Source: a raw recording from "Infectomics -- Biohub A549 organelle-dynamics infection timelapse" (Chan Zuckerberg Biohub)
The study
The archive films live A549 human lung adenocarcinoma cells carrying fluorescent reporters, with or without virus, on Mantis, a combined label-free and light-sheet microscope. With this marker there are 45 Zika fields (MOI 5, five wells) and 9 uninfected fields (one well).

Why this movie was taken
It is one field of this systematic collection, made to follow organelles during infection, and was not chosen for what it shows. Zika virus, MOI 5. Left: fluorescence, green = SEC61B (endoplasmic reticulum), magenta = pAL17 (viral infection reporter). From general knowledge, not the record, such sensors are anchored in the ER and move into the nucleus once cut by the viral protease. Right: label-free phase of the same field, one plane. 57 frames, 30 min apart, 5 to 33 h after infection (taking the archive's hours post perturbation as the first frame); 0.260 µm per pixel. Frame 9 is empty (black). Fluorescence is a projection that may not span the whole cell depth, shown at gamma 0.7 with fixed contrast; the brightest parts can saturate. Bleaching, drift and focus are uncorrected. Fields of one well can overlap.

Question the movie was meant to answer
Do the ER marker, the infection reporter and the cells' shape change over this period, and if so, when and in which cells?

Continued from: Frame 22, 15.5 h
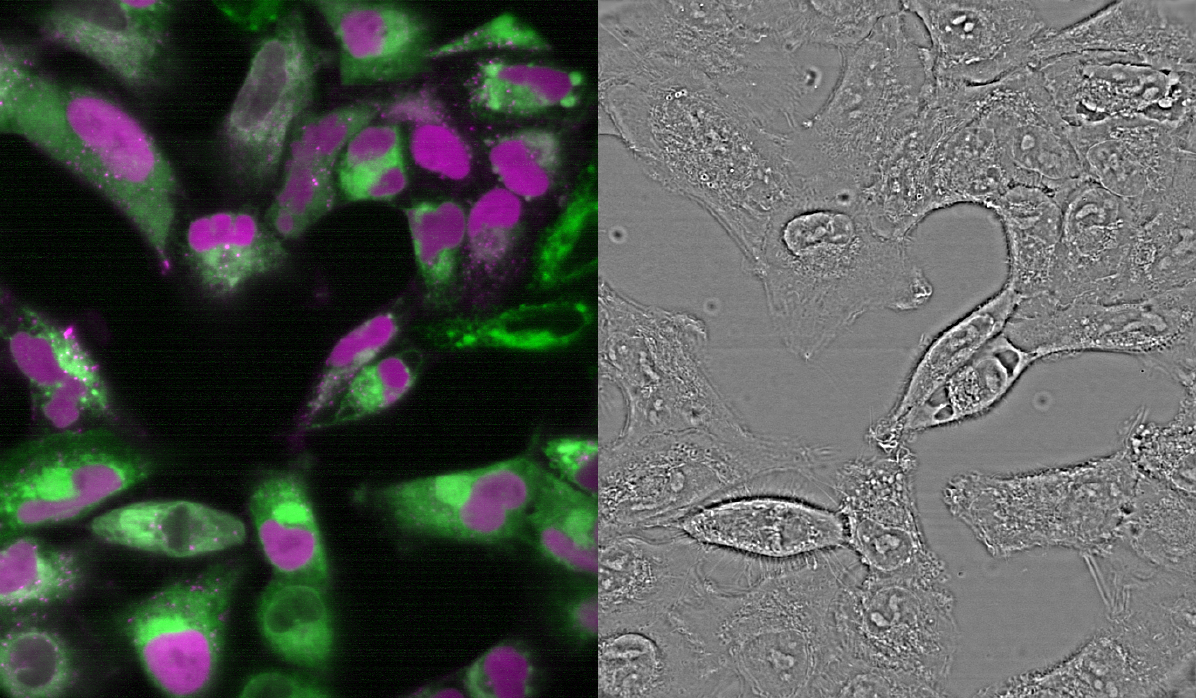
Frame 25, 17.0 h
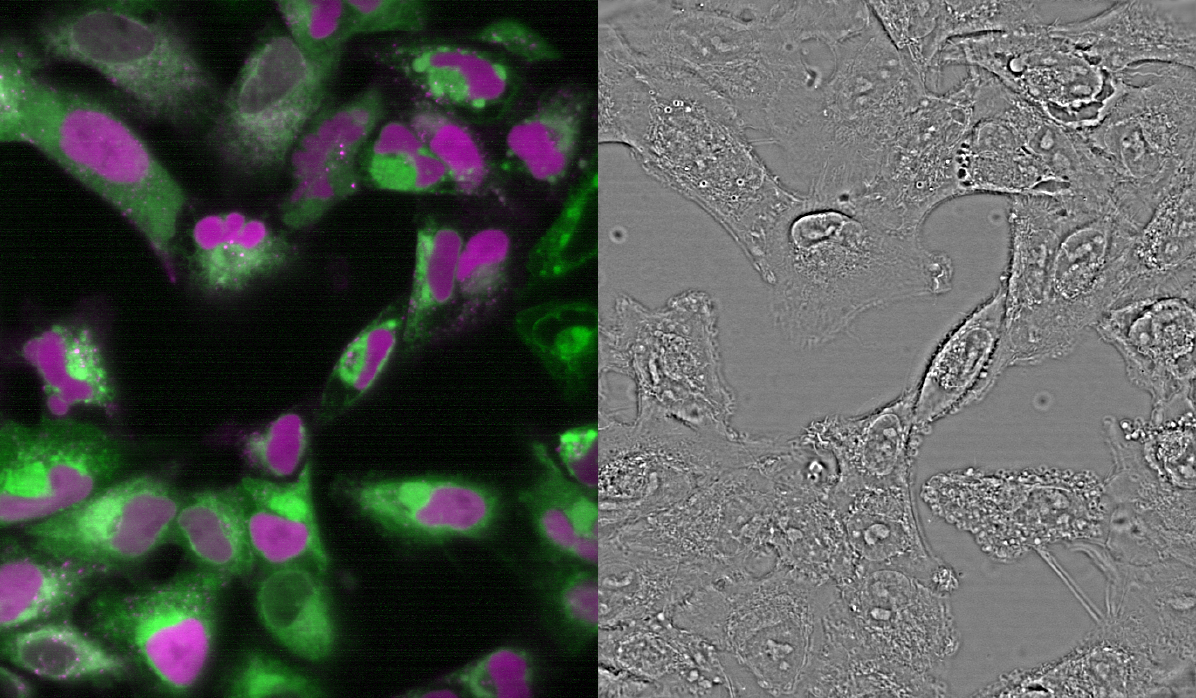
Reporter cleavage and nuclear import can now be separated in time from division. The metaphase cell divides by 16.0 h, and its daughters' new nuclei are at first poorer in pAL17 than the cytoplasm; both then fill visibly by 16.5–17.0 h. This favours import of soluble, already cleaved reporter through rebuilt envelopes, perhaps with continuing cleavage, over trapping at envelope closure. A neighbouring cell just below keeps a pAL17-poor nucleus, but it holds little pAL17 in its cytoplasm either; with so little reporter its dark nucleus is only weak evidence that infection lags there, though its ER is also still distributed.

The vacuolated cell loses its clear spaces by 16.0 h and is again a slender spindle, its SEC61B mass still flattening the nucleus. Such rapid reversal weakens my swollen-ER reading; transient fluid-filled vacuoles seem likelier. Its SEC61B-poor companion migrates away and joins the lower group.

Elsewhere the ER bodies persist among deformed nuclei: the divided upper cell's split nucleus still wraps a dense SEC61B mass, and the earlier daughter's nucleus resolves into three lobes. The left-edge cell contracts, roughens and partly respreads, while the cell right of the lower gap narrows and becomes coarsely granular, so far without clear death.

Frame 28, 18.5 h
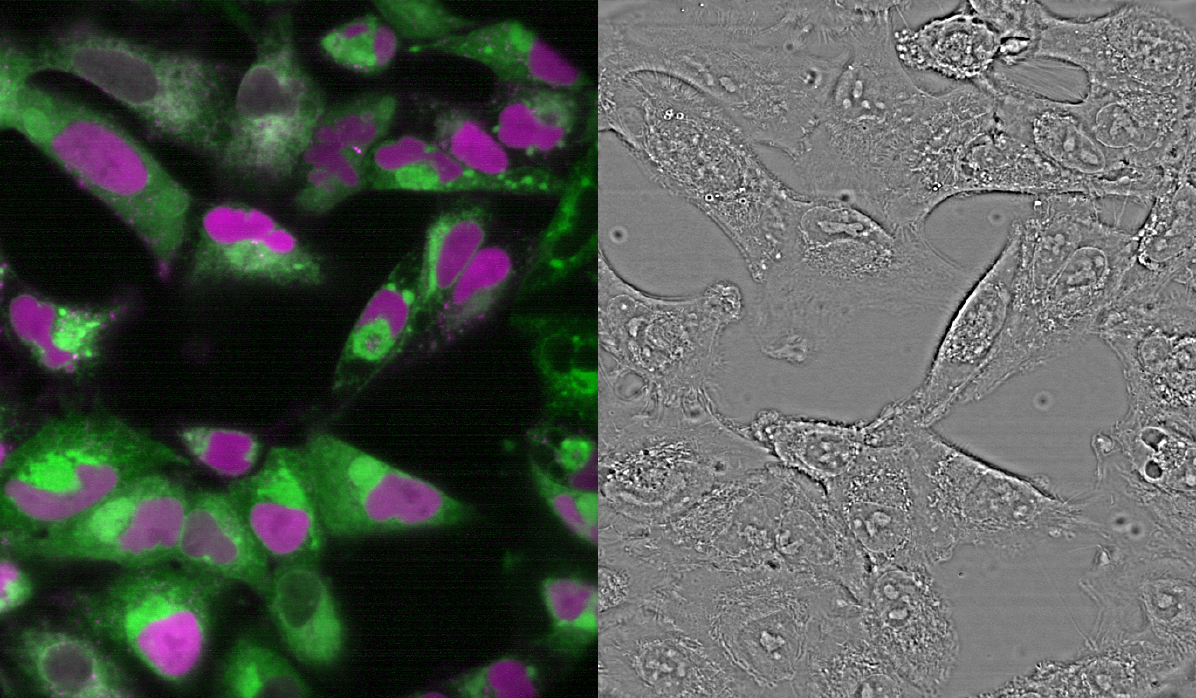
Infected cells keep their ER bodies through bouts of violent but reversible surface contraction. The SEC61B-poor cell that joined the lower group blebs vigorously at 17.5 h, yet is smooth by 18.0 h and stretched along its neighbours by 18.5 h, its pAL17-rich nucleus notched. Transient detachment of membrane from the actomyosin cortex would fit better than death. The coarsely granular cell likewise spreads into a smooth triangle, so its roughening was not terminal.

In the slender cell, SEC61B now forms a clear ring around a pAL17-containing centre, perhaps ER packed around the centrosome or Golgi region; a replication site is possible but untested. Below, the two recent daughters' nuclei become indented beside SEC61B-rich regions, suggesting that deformation redevelops within about 2.5 h of division. Their neighbour's nucleus remains pAL17-poor.

The divided upper cell carries clear vacuoles at both ends, largest at 17.5 h; they narrow at 18.0 h and have nearly gone by 18.5 h, while others show in a right-edge cell, supporting transient vacuolation. An ER-rich cell above contracts strongly by 18.5 h; its fate is open.

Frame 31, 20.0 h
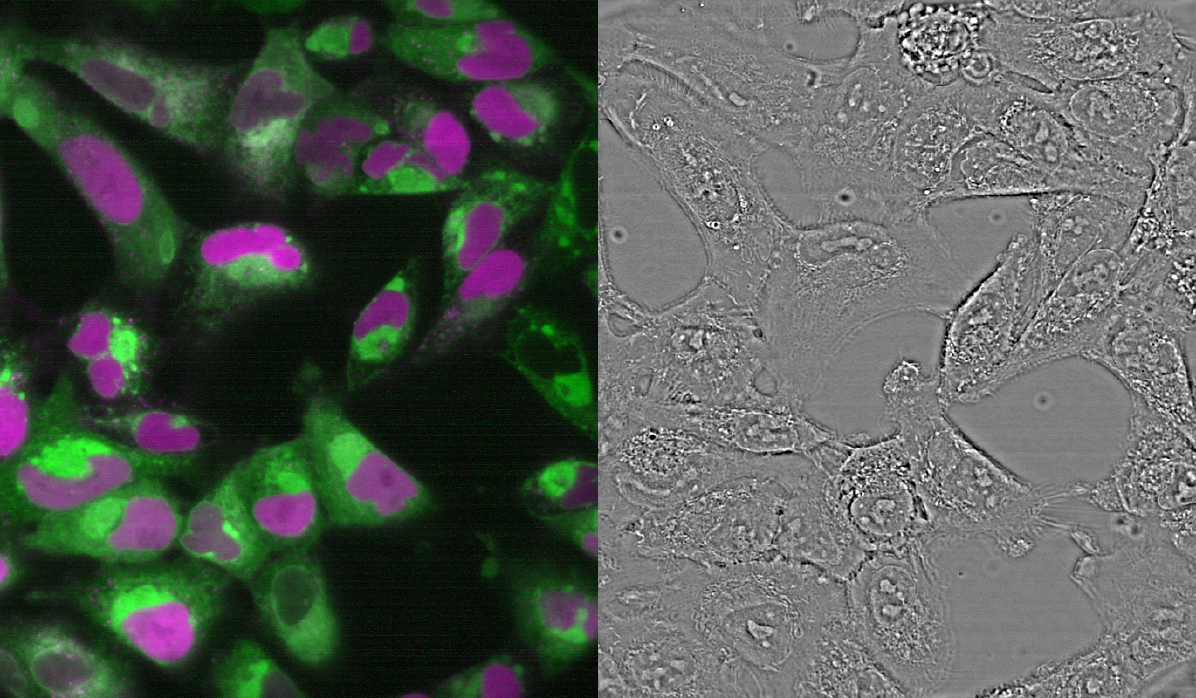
Nuclear pAL17 begins to rise without division in cells that had lagged. The two upper cells with pAL17-poor nuclei, daughters of the 13 h division, gain a little by 20.0 h, though their nuclei are still no richer than the cytoplasm. One nucleus, intermittently notched since about 17.5 h, sits against a brightening SEC61B mass, while the other acquires a small side lobe. This favours later onset of protease activity with ER crowding, though which comes first is unclear here. The pAL17-poor cell below the lower group keeps an oval nucleus.

The left-edge cell shows that nuclei can be reshaped in interphase: its SEC61B consolidates from coarse puncta into a compact body while its nucleus, lobed for many hours already, resolves into two rounded lobes with no mitotic rounding. Pressure from the ER body could contribute to the rearrangement. It does not explain how the lobing began, since this cell may have divided around 9 h, and faulty division remains a good source. The SEC61B-poor cell also develops a deep notch holding ER.

In the long upper-left cell, a SEC61B body far from the nucleus becomes a rim and flattens, perhaps ER around a vacuole. The contracted top cell blebs persistently without respreading, but death is not established.

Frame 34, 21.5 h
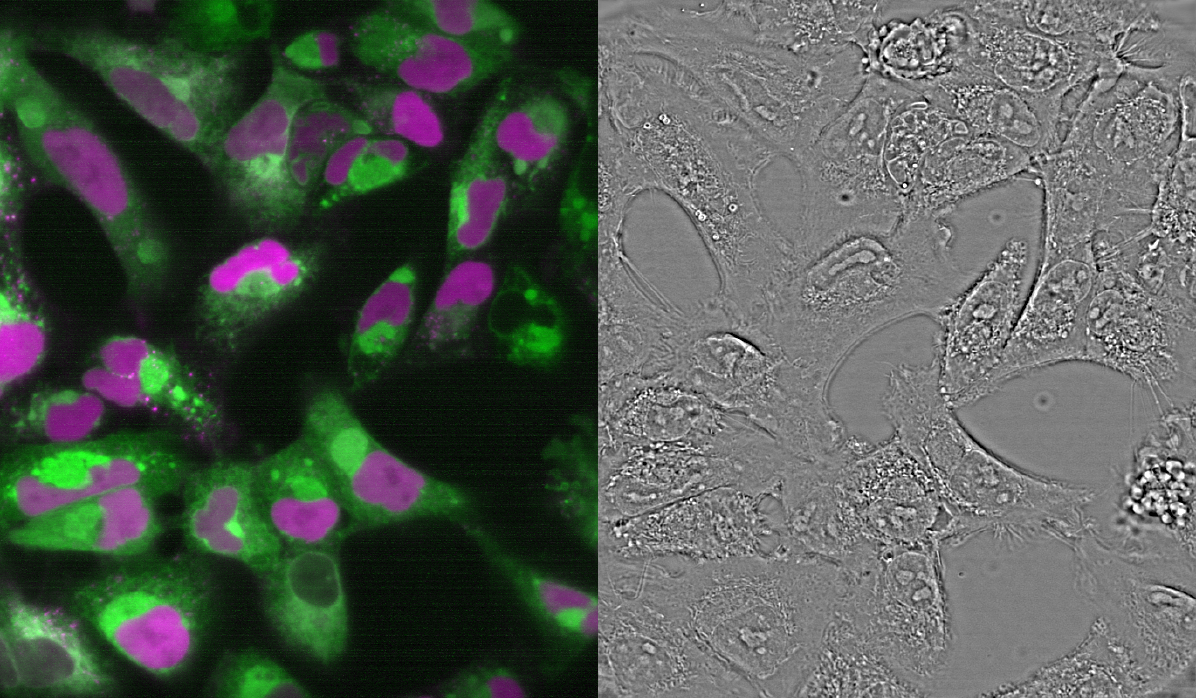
One right-edge cell is now the strongest candidate for death in this field. At 20.5 h it still holds a compact SEC61B body and nuclear pAL17; by 21.0 h it has rounded into a mass of blebs, and only faint, granular SEC61B and almost no nuclear pAL17 remain. Losing both signals, which the earlier recovering blebbers did not, would fit membrane rupture, although detachment out of the light-sheet's depth could also dim them. The top blebbing cell, in contrast, keeps its ER body and pAL17-positive nucleus, and its blebs subside by 21.5 h.

In the left-edge cell, the two nuclear lobes press together with SEC61B between them, probably apposed envelopes, while ER-rich puncta trail into a new extension. The SEC61B-poor neighbour's notch becomes shallow as the cell draws in, so indentation can partly reverse. In the long upper-left cell, the rimmed structure becomes a filled, rounded body again, weakening my vacuole reading.

The cell below the lower group remains pAL17-poor, with an oval nucleus and distributed ER.

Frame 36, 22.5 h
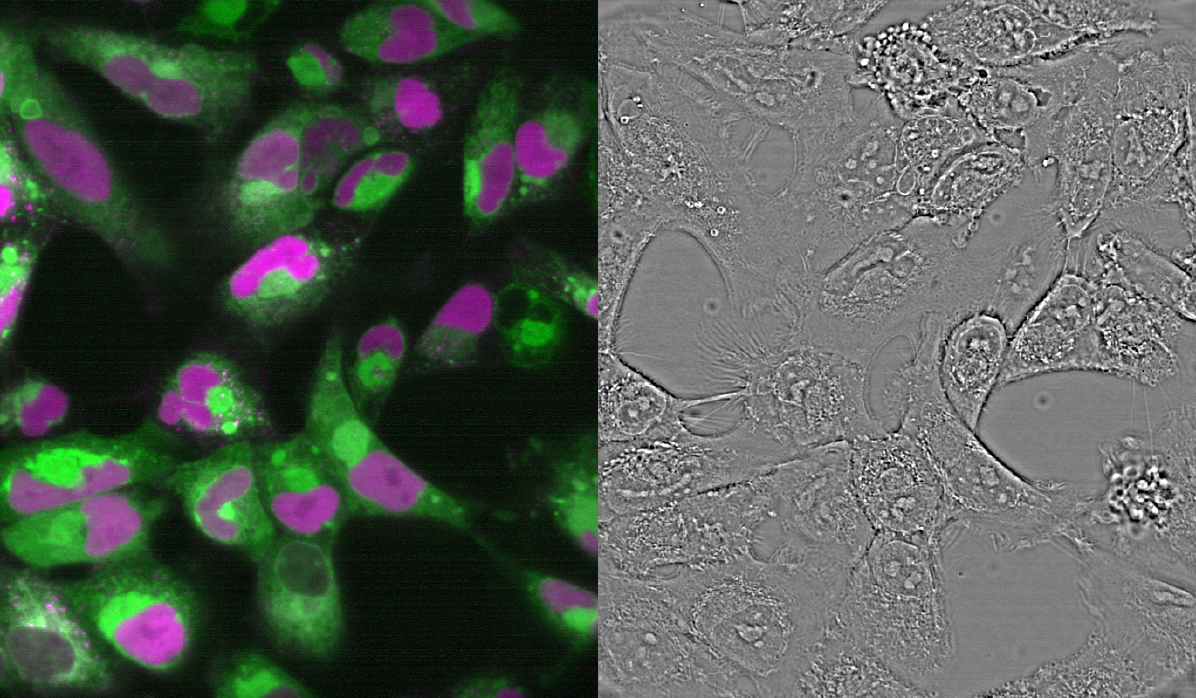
Nuclear deformation spreads further, and the left-edge cell shows how plastic these infected nuclei are. As that cell pulls away from its neighbour, one nuclear lobe stretches into the trailing side by 22.0 h and recoils by 22.5 h into a three-lobed cluster around the compact SEC61B body. Taut processes and a fan of retraction fibres suggest that traction transmitted through the cytoskeleton helps shape the lobes, along with pressure from the ER body.

The two upper daughters that lagged now commit clearly. Their nuclear pAL17 is about 1.7 and 2.4 times its 20 h level and has passed the cytoplasm, with no mitosis, while SEC61B brightens beside nuclei that notch more deeply. Late protease activity explains this better than leakage.

The suspected dying cell remains a shrinking cluster of vesicles without recovery, strengthening the case for death. The top blebbing cell becomes heavily beaded again, so its calm at 21.5 h was only a pause; it keeps both signals, though its nucleus is a thinner sliver against the ER mass.

The slender cell shortens while its ER ring persists. In the long upper-left cell, one SEC61B body is rimmed again, reviving the vacuole possibility. The cell below the lower group remains pAL17-poor.

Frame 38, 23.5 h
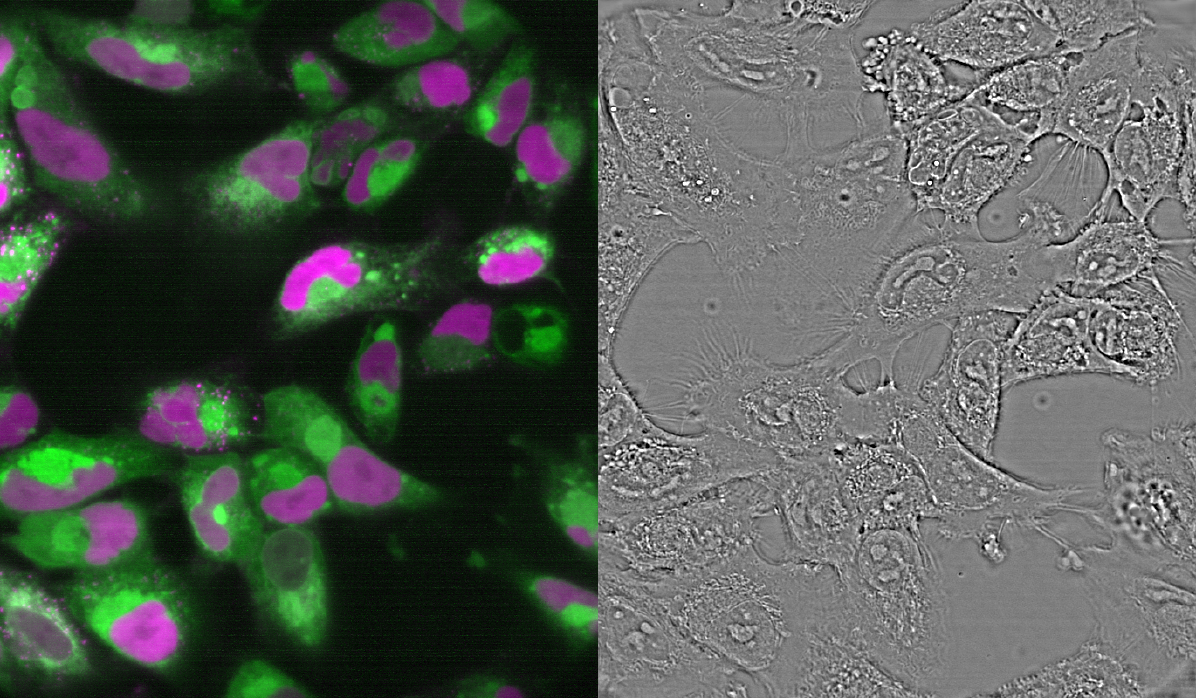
Migration and traction dominate this hour, while the ER bodies travel with their cells largely intact. A strongly pAL17-positive cell crosses in from the right edge, stretched at 23.0 h and compact with a thin tail by 23.5 h. The left-hand cell facing it moves toward it, its nucleus still bent around the ER mass while SEC61B puncta extend into the advancing side. The upper-right cells draw back, opening a gap spanned by retraction fibres. In the slender cell, shortening has reversed: it lengthens and gathers SEC61B at the other nuclear pole, while its ER ring persists.

The right-hand cell with a dense SEC61B body has almost no pAL17 anywhere. Low reporter expression could explain this, so it neither excludes infection nor proves the body is viral.

The top cell's blebs again retreat to one side, whereas the suspected dying cell stays vesiculated. Below the lower group, the pAL17-poor cell's ER becomes denser on one side of its nucleus, and its nuclear pAL17, nearly flat until about 20 h, starts to climb; the signal is still faint and no higher than in the cytoplasm, but the steady gain suggests that the protease is becoming active there too.

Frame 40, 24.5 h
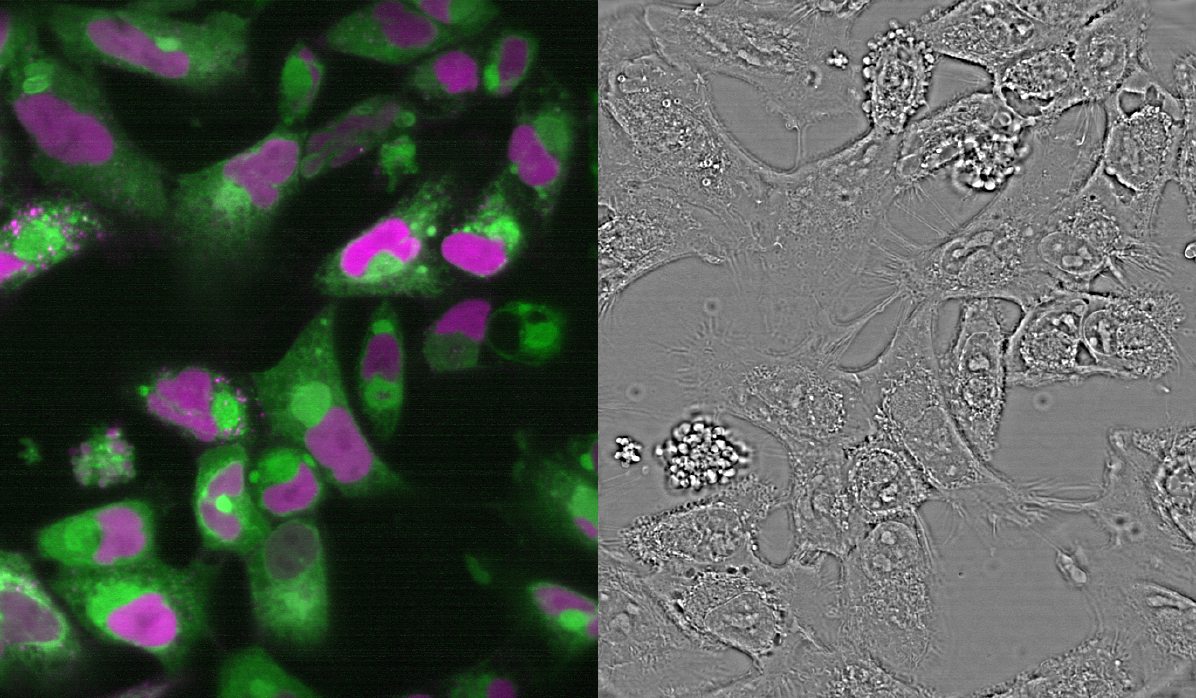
Two cells that carried both ER bodies and nuclear pAL17 now break apart, giving the clearest evidence yet for death. In the lower-left group, a spread cell with dense SEC61B above a long nucleus has collapsed into blebs by 24.0 h, its pAL17 confined to a shrunken, irregular nucleus. By 24.5 h it is a smaller cluster of vesicles, with pAL17 in separate rounded bodies and a detached fragment nearby. This resembles apoptosis, with caspase-driven contraction and nuclear breakup, though infection as the cause is unproven.

The upper cell whose crescent nucleus flanked an ER mass holds until 24.0 h, then becomes a tight bleb cluster by 24.5 h, retaining granular SEC61B but almost no nuclear pAL17. Reporter escape is likely, but recovery remains possible.

The top cell sheds a vesicle cluster yet keeps its body. The two pAL17-rich neighbours come closer together. The lagging nucleus of the lower group stays oval, but its pAL17 keeps climbing and now slightly exceeds its cytoplasm, so reporter entry is under way before any clear indentation.

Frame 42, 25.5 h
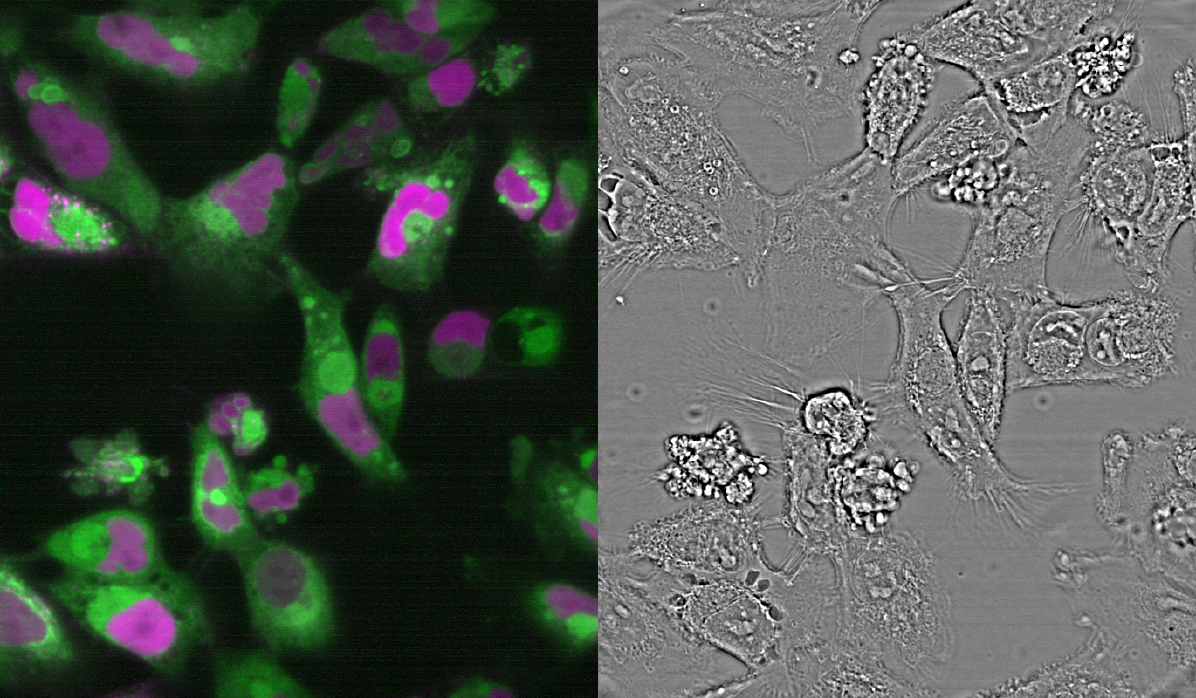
Cell collapse now strikes several cells at once, each of them carrying nuclear pAL17. In the lower group, the cell with a lobed nucleus and compact SEC61B body is still spread at 25.0 h. By 25.5 h it has contracted sharply, leaving a fan of retraction fibres, and its pAL17 lies in several small rounded bodies beside the surviving ER mass. The neighbour whose nucleus cupped dense ER blebs over the same half hour, its nucleus shrunken but still pAL17-positive. An upper-right cell blebs from 25.0 h and ends as granular SEC61B with almost no nuclear pAL17. Apoptosis probably explains the nuclear breakup, while reporter loss suggests later membrane failure; infection as the trigger remains unproven, and earlier blebbers recovered.

The upper crescent-nucleus cell has not recovered, and the lower-left corpse loosens into larger vesicles, losing most pAL17; both strengthen the case for death.

ER bodies alone do not set the timing: the slender cell keeps its ring, and the strongly pAL17-positive nucleus bends further around its ER mass without collapse. The lagging lower cell stays spread with an oval nucleus, while its nuclear pAL17 has about doubled since 22.5 h.

